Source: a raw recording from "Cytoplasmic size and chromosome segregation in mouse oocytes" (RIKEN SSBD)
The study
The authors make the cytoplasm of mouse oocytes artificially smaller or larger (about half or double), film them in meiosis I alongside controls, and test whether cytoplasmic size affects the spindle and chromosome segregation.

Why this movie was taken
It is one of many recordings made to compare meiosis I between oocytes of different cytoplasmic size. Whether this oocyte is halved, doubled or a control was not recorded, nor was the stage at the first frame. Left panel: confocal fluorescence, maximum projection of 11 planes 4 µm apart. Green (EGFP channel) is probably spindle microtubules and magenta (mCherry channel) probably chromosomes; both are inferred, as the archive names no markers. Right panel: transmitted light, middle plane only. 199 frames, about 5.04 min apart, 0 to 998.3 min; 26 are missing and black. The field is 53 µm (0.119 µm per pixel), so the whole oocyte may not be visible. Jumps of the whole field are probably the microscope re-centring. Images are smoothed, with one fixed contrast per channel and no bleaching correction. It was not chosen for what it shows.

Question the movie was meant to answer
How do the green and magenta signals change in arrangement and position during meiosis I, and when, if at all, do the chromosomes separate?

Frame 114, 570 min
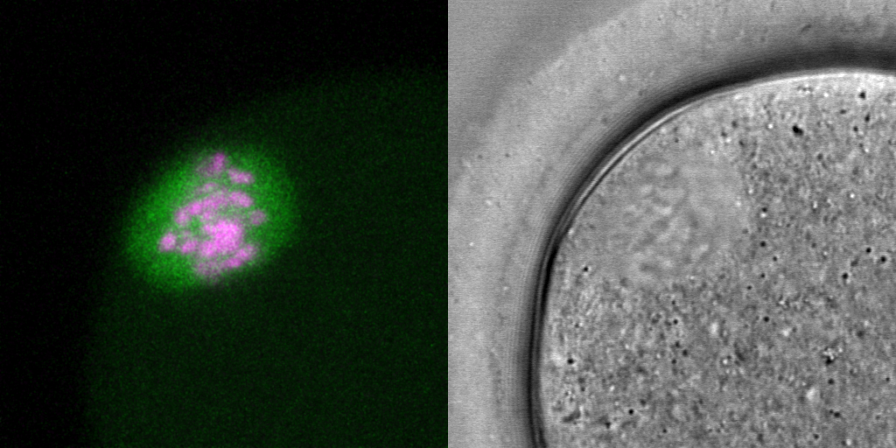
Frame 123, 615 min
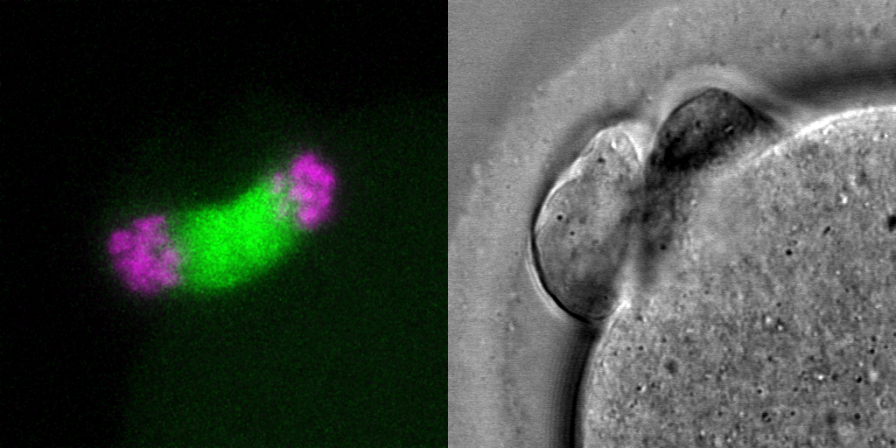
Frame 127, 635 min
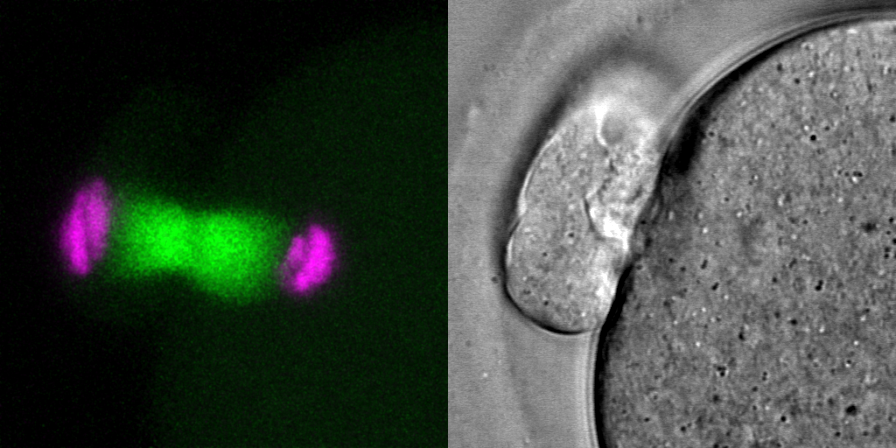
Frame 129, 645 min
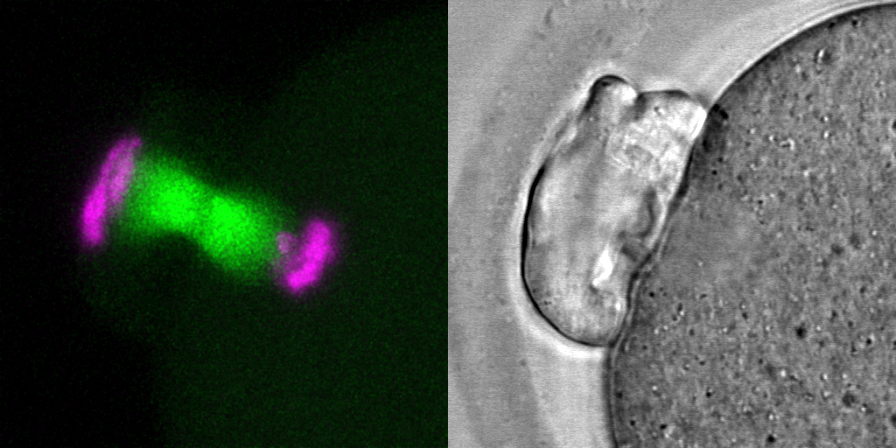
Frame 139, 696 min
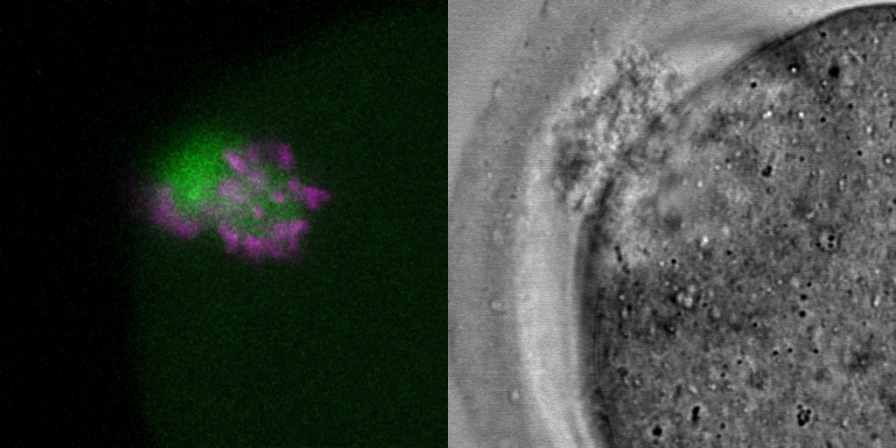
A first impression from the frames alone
Paired bulges over both homologue sets in anaphase I, followed by loss of one bulge and spindle rotation. Seen: at 605-625 min two bulges flank a cleft, with one homologue set in one bulge and the other set beside the second. By 635-655 min one bulge is gone, the spindle has swung across the cortex, and the set beside it lies deep under a smooth edge. Known: paired bulging with collapse of one is described for mouse anaphase II, where the spindle starts parallel to the cortex. Inference: a meiosis I spindle that has not turned radially before anaphase may use the same symmetry-breaking, so that rotation decides which homologues are discarded after they have separated. The study's background does not predict this, and it could depend on cytoplasmic size.

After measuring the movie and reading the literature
Two bulges, one polar body, turning spindle
In one of three dividing mouse egg cells, the first division began roughly side-on to the surface under two bulges and, within about 30 minutes, the spindle stood end-on with one bulge left, resembling what is already described for the second division.

The tests that the claim needs most, a z-stack and cortical actin, myosin or Cdc42 imaging, cannot be run on these projections, and the frame in which the second bulge disappears is black. My protrusion-area test of its fate failed. What follows is geometry in 1 of 3 dividing oocytes.

A mouse oocyte usually brings its first meiotic spindle to the surface pole-first, and anaphase pushes one homologue set into one protrusion. In the second division the spindle lies flat, two protrusions rise over the two chromatid sets, the midzone furrows from one side, the spindle rotates and one protrusion collapses (PMC8448345). The first reader saw the second pattern in a first division.

Much of that is in the pixels. At frame 120 the cortex is smooth; at 121 the homologues are 13 µm apart, nearly equally far from the outline (9.4 and 10.0 µm), and two bulges flank a cleft, visible also in boosted green. The spindle lies 54–76° from the local radius through frame 125 and 3–12° in frames 127–131, while the sets diverge to 2.4 and 16.5 µm. These are projected angles from rough partial-circle fits. The projection could exaggerate the turn or hide a bulge passing out of view, but would hardly create two lobes also seen in transmitted light.

The deep set is never inside the second bulge, and that bulge may have merged into the polar body rather than collapsed.

L39 also enters anaphase obliquely and makes several lobes, but its extra lobe is away from the deep set and persists as a chromatin-free sphere. L31 starts about radial and shows one polar body, with two black frames at the critical time. L7 shows no anaphase. Three cells cannot establish an association with orientation, and lobing of a broad polar cap remains a serious rival.

The claim that rotation decides after separation which homologues are discarded is not supported: in 3 of 3 oocytes the expelled set was already nearer the outline in the first separated frame, though two gaps are only 0.4–0.6 µm.

The nearest paper opened, PMC6168559, describes untreated meiosis I oocytes with non-perpendicular spindles that furrow the near cortex and, when one pole anchors, divide asymmetrically; it cites an earlier claim of rotation after a parallel start. Only the bulge pair is left as new. The source paper's text was not available. This is a modest new case of a known kind, with mechanism and size dependence untested.

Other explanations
1) Multi-lobed blebbing of one broad polar cap, bulge 2 owing nothing to the deep set. For: L39's several lobes and chromatin-free sphere away from the deep set; chromatin never enters bulge 2. Against: in the main movie the bulges sit roughly over the two spindle ends, with a cleft over the midzone. About 30%.
2) One folded protrusion, or bulge 2 merged into the polar body rather than collapsing. For: dividing line at frames 127–128 and missing frame 126. Against: separate lobes and a cleft through frame 125. About 30% for the fate of bulge 2; it leaves the orientation change standing.
3) Turning or tilt out of the plane, seen through the projection, gives or exaggerates the rotation. For: no z-stack, moving field, missing frame. Against: set separation grows smoothly 20.3, 21.4, 22.9, 27.0 µm while cortex distances diverge. Under 10% as a complete account; it may contribute.
4) Processing or splicing artefact. Against: both fluorescence channels and transmitted light agree over consecutive frames. Under 2%.

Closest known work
PMC6168559 (opened), nearest. Untreated mouse oocytes in meiosis I: non-perpendicular spindles at anaphase onset (n = 14 measured), near-side furrowing (n = 11), and non-perpendicular spindles in which one pole anchors, protrudes and divides asymmetrically (n = 13; Fig. 8f by caption). Its introduction says some findings suggest a parallel meiosis I spindle that rotates 90° after anaphase. Same: division, orientation, outcome. Left as new: only the pair of bulges with one no longer seen, in 1 oocyte; the passages read do not describe that for meiosis I.
PMC8448345 (opened): in anaphase II, two protrusions over the two DNA clusters, midzone ingression, rotation, collapse of one; early cluster position biases the direction. Same sequence, but meiosis II, with actin, myosin and 3D data.
PMC3690527 (opened): two Cdc42-GTP protrusions in anaphase II; the first polar body can form without Cdc42/N-WASP, which weakens a simple transfer of mechanism.
PMC3179692 (opened): unilateral midzone furrow plus cap protrusion with rotation in meiosis II.
PMC9993042 (opened): says actin in meiosis I is restricted to the cortex over the proximal pole; actin was not imaged here.
PMC7341875 (opened): protrusion versus bulge pathways after Nampt depletion in meiosis I; no paired bulges in the passages read.

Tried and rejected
Protrusion area outside a fitted circle, to tell retraction from merging: failed, because the field holds only part of the oocyte. Free circle fits often hit the radius bound, so angles were repeated with bulges masked and radii fixed at 33 and 38 µm. Other4 fits stay poor; frame 103 reads 74–75° there against 24° in the free fit and is unusable. One L31 free fit (frame 119) gave 30° against 2–8° in frames 117, 118 and 120, showing the scatter. Chromatin-ellipse time course used only to locate anaphase (output truncated for other4). Cytoplasmic-size link dropped: no labels. Searches for paired meiosis I protrusions found no direct report. Not run, because the data do not allow it: z-stack angle, F-actin/myosin/Cdc42 imaging, perturbation.

